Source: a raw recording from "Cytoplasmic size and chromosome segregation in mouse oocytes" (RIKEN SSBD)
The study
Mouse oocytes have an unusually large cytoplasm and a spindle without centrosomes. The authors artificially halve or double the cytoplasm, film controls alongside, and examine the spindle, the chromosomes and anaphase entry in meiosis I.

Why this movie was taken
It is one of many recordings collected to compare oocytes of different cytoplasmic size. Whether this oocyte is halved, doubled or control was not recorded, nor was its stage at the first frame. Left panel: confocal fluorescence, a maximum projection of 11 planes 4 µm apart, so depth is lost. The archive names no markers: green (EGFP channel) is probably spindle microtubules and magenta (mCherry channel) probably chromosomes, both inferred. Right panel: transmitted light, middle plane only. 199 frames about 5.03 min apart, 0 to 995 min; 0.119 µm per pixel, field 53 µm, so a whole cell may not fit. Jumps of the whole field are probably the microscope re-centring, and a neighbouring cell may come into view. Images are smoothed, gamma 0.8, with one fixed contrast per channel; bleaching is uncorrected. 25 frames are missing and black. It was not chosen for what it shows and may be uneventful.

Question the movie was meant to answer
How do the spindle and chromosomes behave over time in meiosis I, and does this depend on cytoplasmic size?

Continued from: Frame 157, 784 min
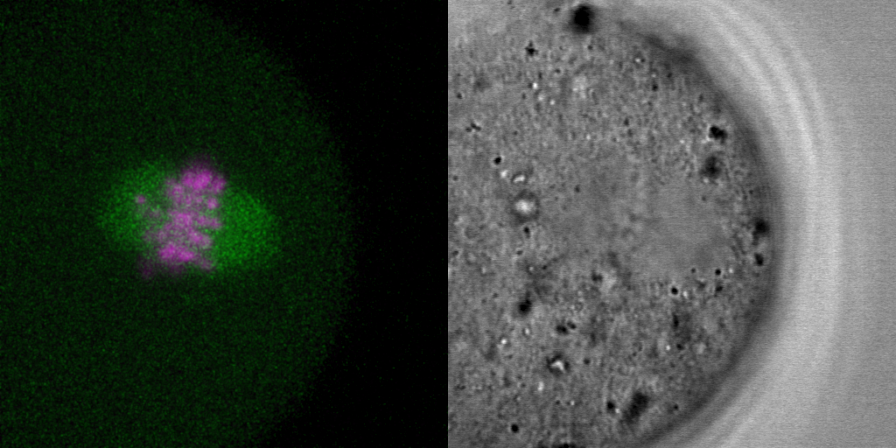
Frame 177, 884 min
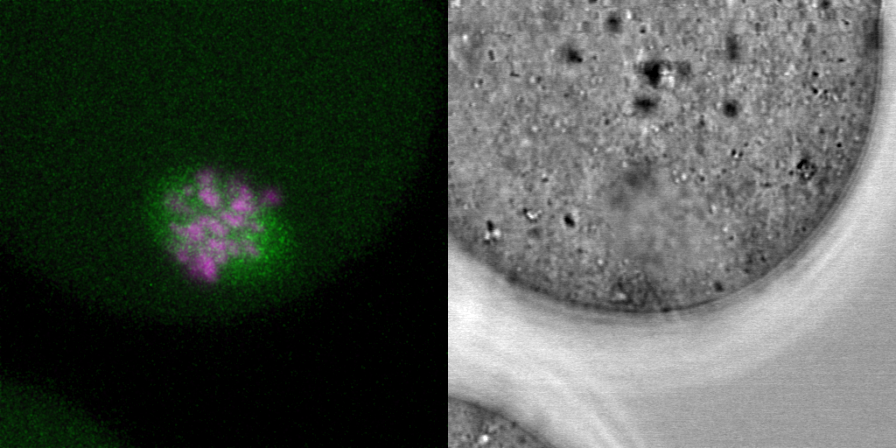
The oocyte holds metaphase II for another 100 min: no two chromosome sets separate, and the spindle stays bipolar at about 21 µm when side-on. A mostly compact plate persists, consistent with continued APC/C restraint.

Alignment remains imperfect. One small body lies near a pole at 799 and 819 min, and another appears faintly in the opposite half at 799 min; at 869 min one sits just beyond a pole, about 11 µm from the plate. These may be poorly attached dyads or prematurely separated chromatids, but their identity cannot be tracked.

The spindle turns roughly 90° by 834 min, then shortens in projection by 884 min as its plate partly faces us. Its projected distance from the visible cortex falls from over 20 to about 11 µm over the same 50 min. Both changes would fit a cortex-parallel spindle carried from above or below toward the side by whole-cell rolling, as the shifting organelles and sharpening edge suggest. This weakens the detachment idea of 784 min, although independent spindle movement remains possible.

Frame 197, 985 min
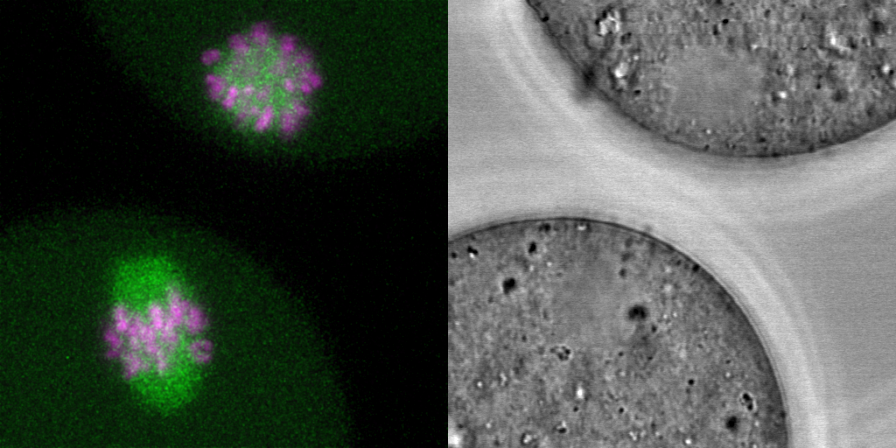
The oocyte keeps its meiosis II spindle bipolar for another 100 min without anaphase, so restraint of the APC/C probably persists. When the spindle is side-on at 920–935 min, it is about 22 µm long and its plate mostly only 5–6 µm deep, tighter than at 643 min. A small body lies near or just beyond one pole from 895 to 930 min, 8–13 µm from the plate centre and farthest at 925 min. At 935 min a faint one is only about 5 µm away, and at 940 min one touches the plate's edge; none stands apart at 950 min. If this is one body, it lingered at the pole and then congressed within about 10 min, as expected once a kinetochore is caught by microtubules from the opposite half.

By 970–985 min the spindle is end-on, and its chromosomes form a radial rosette about 14 µm wide, the same width as the side-on plate. Both views keep the spindle a few micrometres from the visible cortex, and parallel to it when side-on, which argues further against the detachment considered at 784 min.

Re-centring brings a neighbouring oocyte into view by 985 min. Its bipolar spindle, with loosely equatorial chromosomes, is brighter, consistent with bleaching in the filmed cell, though expression may differ; its meiotic stage is unclear.

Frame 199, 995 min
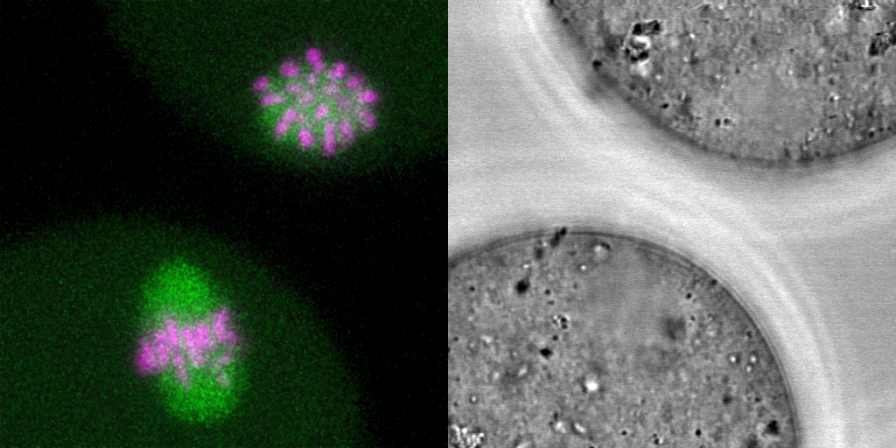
The oocyte keeps its meiosis II chromosomes at metaphase to the end of the recording, more than 6 h after they first formed a plate, with no anaphase. Its plate still faces us, and the chromosomes resolve into distinct rods, with the outer ones pointing outward. About 20 bodies can be counted, matching the 20 dyads expected if homologues were shared equally in meiosis I, although overlap makes the count approximate. By 995 min the disc looks slightly oval, about 15 by 13 µm, and microtubules show along one edge, so the spindle has probably tilted a little. The sustained hold fits Emi2-restrained APC/C in an unfertilised egg.

The neighbouring oocyte's chromosomes seem to form two rows at 990 min but make a single, narrower band by 995 min. This was therefore probably a tilted ring-shaped plate, not anaphase, as its spindle stays near 18–20 µm. Its meiotic stage remains uncertain.

Since the filmed oocyte's size class is unknown, its timing alone cannot show an effect of cytoplasmic volume.

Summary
The oocyte must halve its chromosome number twice without centrosomes while keeping nearly all its cytoplasm. Its nuclear envelope broke down at 20–25 min, and chromosomes condensed as presumed microtubules multiplied around them (35–55 min). The array was elongating by 65 min and about 30 µm long by 80–96 min, before the chromosomes aligned; a compact equatorial plate formed only by about 266 min, with one chromosome still at its edge at 307 min. Homologues were still together at 488 min but separated by 498 min, 7.7–8 h after breakdown, presumably once the APC/C released separase.

The spindle lay nearly parallel to the cortex, so the furrow first raised two lobes. Spindle rotation then left one chromosome set in a single polar body (508–523 min). The microtubule bridge thinned and vanished by 578 min. Without re-forming a nucleus, the oocyte built a meiosis II spindle by about 598 min and gathered its chromosomes by 613 min. It held them to 995 min without anaphase, consistent with Emi2-mediated metaphase II arrest.

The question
The movie answers the question partly. It shows clearly how one oocyte's spindle and chromosomes behave: slow alignment over hours (80–266 min), a spindle shortening from about 30 to 24 µm meanwhile, a plate still intact at 488 min, and two sets about 21 µm apart by 498 min, compact by 508 min, with none visibly left behind. A missing frame, projection and tilt limit the exact anaphase time and any judgement of alignment just before it.

It does not answer whether cytoplasmic size matters. The cell measures about 56–61 µm across both before and after division. Three other recordings of the set give roughly 58, 70 and over 80 µm by the same outline, so this oocyte is among the smaller ones, compatible with a halved cell but unproven. A size effect would require many oocytes of known class, compared for alignment, anaphase timing and segregation errors.

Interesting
First, division began almost symmetrically, with two lobes at 508 min, yet only one persisted, becoming an apparently large polar body (about 27 by 20 µm). Cortical contraction and flow may rescue asymmetry late, as in anaphase II, where one of two protrusions collapses as the spindle rotates (PMC8448345); a small cell or late spindle migration could explain the parallel start. The resolution is clear, the cause uncertain. Three-dimensional membrane imaging with local myosin or Arp2/3 inhibition would test it.

Second, both daughters' chromosomes loosened by 588 min, but only the oocyte formed a plate; the polar body's stayed scattered through 633 min. Shared Cdk1 activity but insufficient spindle factors or pole organisers could explain this. I am fairly sure of the difference, less of its cause. Cdk1 sensors, MTOC markers and cytoplasm transfer would help.

Third, small bodies repeatedly strayed from the meiosis II plate between 648 and 930 min, up to three at once, some near or beyond a pole; the last apparently rejoined the plate by about 940 min. They could be unstably attached dyads or separated chromatids; their small size and weak signal lean toward chromatids. My confidence is moderate, as about 20 bodies at 995 min argue against gross loss. Kinetochore tracking and chromosome spreads would distinguish these.

